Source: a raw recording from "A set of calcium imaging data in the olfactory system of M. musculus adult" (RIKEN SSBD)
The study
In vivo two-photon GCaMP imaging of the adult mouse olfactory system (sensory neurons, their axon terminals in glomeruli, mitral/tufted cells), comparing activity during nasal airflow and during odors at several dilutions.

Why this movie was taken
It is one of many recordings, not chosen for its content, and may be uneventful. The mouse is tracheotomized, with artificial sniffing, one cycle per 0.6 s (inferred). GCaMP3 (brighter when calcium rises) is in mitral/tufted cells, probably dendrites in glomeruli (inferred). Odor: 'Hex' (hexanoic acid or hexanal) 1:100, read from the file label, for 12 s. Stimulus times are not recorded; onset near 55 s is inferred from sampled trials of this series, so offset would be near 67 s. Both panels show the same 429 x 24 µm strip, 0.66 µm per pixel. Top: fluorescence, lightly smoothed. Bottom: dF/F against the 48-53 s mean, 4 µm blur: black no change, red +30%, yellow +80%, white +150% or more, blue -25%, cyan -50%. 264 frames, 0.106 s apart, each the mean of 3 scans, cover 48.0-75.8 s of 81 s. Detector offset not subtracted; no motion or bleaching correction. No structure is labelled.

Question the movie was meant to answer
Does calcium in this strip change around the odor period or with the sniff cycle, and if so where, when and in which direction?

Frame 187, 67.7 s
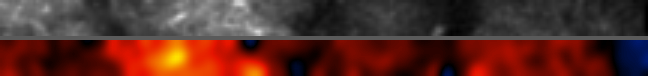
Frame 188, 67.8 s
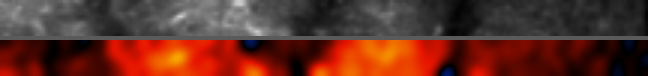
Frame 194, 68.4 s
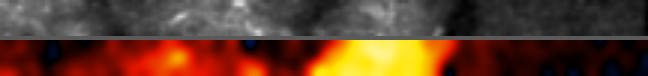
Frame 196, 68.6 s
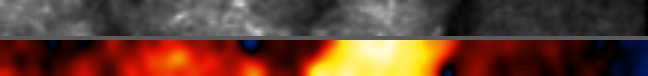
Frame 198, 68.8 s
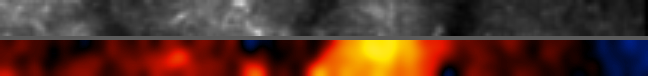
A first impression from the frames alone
After the inferred odor offset, one glomerular territory rebounds strongly while its neighbour falls nearly silent. Seen: dim-territory peaks had fallen from above +150% to about +55% by 60-62 s. From 67.8 s they return and grow over about five sniffs to +130-140% at 70.3 s, then wane but still pulse at 75.8 s. The second bright stretch drains to about +10% with only a faint pulse. Notes: three other trials of this odor repeat the rebound. Inference: a brief off response or residual odor acting at constant sensitivity fits poorly, because the peaks grow while odor should be clearing. Recovery of very sensitive, adapted or depolarization-blocked sensory axons, or release from local inhibition, fits better. If so, this glomerulus would keep signalling odor for many sniffs after the stimulus and would respond most at an intermediate falling concentration. Background work (PMC6397952, PMC13066794) reports related decrement and offset responses, but the cause here is unknown.

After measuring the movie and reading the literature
One smell-map unit rebounds after odor ends
In four of four repeat recordings of one brain area in what is probably a single mouse, one spot in the smell centre fades during a strong odor, then returns soon after the odor apparently ends and pulses with every artificial sniff until the recording stops about eight seconds later; why it does so was not tested.

Not tested, and not testable with the movies available: the cause. There is no dilution series, odor or valve trace, blank-air trial, terminal imaging or drug for this field.

Seen in 4 of 4 trials of one field: the dim territory beside the dark gap answers odor onset with the largest relative rise in the strip (474-544%), declines to plateau peaks of at most 152-177% and reaches a trough of 22-32% about when the odor is inferred to end. It then returns to 337-370%, growing over three to five sniffs, and still pulses at the end of the movie, 13 pulses later. The last odor sniff, which gives a small rise in the bright neighbour, gives none here in 4/4, though that neighbour's rise is weak in trial 6. The other four regions measured do not rebound. All sub-strips of the territory agree, as does the separately rendered lower panel. Motion, saturation, repeated frames, bleaching and averaging do not explain it.

The rebound follows the 0.60 s sniff cycle. A free-running after-discharge would not need the sniff, so each sniff must supply a drive (inference). Airflow alone is an unlikely source: before odor it moves this territory by about 6%, and the airflow rhythm of the outer regions is lower afterwards in 4/4. The bright neighbours keep a sniff rhythm above pre-odor in 4/4 and their phase steps later at offset, as expected if weak odor still arrives, though the step also moves toward their airflow phase. The dim territory shows no such step; its phase had already drifted during odor. Its onset does not clearly lead, so its high sensitivity is inferred.

The best reading is overdriven sensory neurons recovering while trace odor is still inhaled (about 60%). Release from inhibition acting on the same input is the main rival (about 23%); a selective contaminant or valve event remains possible. The first reader's preference for recovery of sensitive axons is plausible but undecided, and residual odor, which that reader set aside, is probably part of the mechanism.

The nearest known result is PMC11633753: the most sensitive mouse glomerulus adapts rapidly at strong odor and rebounds afterwards, traced to sensory neurons, with depolarization block supported by a model. PMC13066794 describes OFF glomeruli more generally. What is left as new is narrow: for one glomerulus under machine-controlled sniffing, the rebound skips one sniff, then is gated by each later sniff. The source paper could not be read and may plot this trace.

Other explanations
1. Release from local or between-glomerulus inhibition (about 23%). For: bright neighbours fall just before the rise in 4/4; OFF glomeruli are known (PMC13066794); non-monotonic output can be modelled by inhibition (PMC11908152). Against: the rebound is sniff-gated in 4/4, so needs ongoing input. Release acting on residual-odor input is not excluded.
2. Odor re-delivered, valve bounce or a contaminant in the purge line (about 8%). For: no valve trace; hardware would also repeat 4/4. Against: no other region rises again; a contaminant selective for this glomerulus is not excluded.
3. Residual odor at constant sensitivity (about 5%). Against: under presumably steady odor the response fell from about 480% to about 150% in 4/4, so sensitivity or input changed. Residual odor remains part of the best explanation.
4. Raised airflow response after odor (about 3%). Against: L and R fall below pre-odor in 4/4. A selective rise in this glomerulus and A/A2 is not excluded.
5. Motion, bleaching, averaging or display artefact (under 1%). Averaging 3 scans (0.106 s) blurs but cannot create a 0.6 s rhythm; off-period fits in A and A2 are mostly small, up to 3.0% in the motion-affected baseline of trial 7. The strip cannot show what lies outside it, and the 48-75.8 s excerpt cuts off the end of the rebound.

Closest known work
PMC11633753 (opened), nearest. Same: mouse mitral/tufted dendrites in glomeruli, strong odor, one most-sensitive glomerulus adapts rapidly and rebounds after the stimulus (1.35 dF/F, delay grows with strength); attributed to depolarization block in sensory neurons. Different: ethyl tiglate, GCaMP6f, 3 or 60 s odor, drop below baseline; no sniff-by-sniff analysis of the rebound in the passages read.
PMC13066794 (opened in passages): glomerular OFF responses and rebound excitation after odor in mice; mechanism open; no concentration series.
PMC11908152 (opened in passages): increasing-then-decreasing concentration curves in sensitive glomeruli, explained by inhibition; no post-odor rebound in passages read.
PMC6397952 (opened in passages): mitral/tufted cells signalling concentration decrements from sniff to sniff; spikes, not a multi-second rebound.
PMC8059884 (opened in passages): prolonged glutamate input returning slowly after offset.
PMC5890244 (opened in passages): no offset rebound found.
PMC9757753 (fly sensory-neuron depolarization block): cited by PMC11633753, not openable.

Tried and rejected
Lateral motion: jumps near 64 and 67 s in the main movie; other trials rebound without a jump at offset. Fixed regions: trial 6 lay 27 px off and was re-measured; the result held. Scatter from the dim territory into A and A2: sniff-amplitude profile has a minimum between them. General gain in airflow response: L and R fall. Phase delay as evidence for weaker odor: kept for A and A2, withdrawn for the dim territory. Onset latency as evidence of high sensitivity: inconclusive. Indicator build-up: crude deconvolution (0.3 and 0.6 s decay) keeps the low plateau and larger rebound in 4/4.

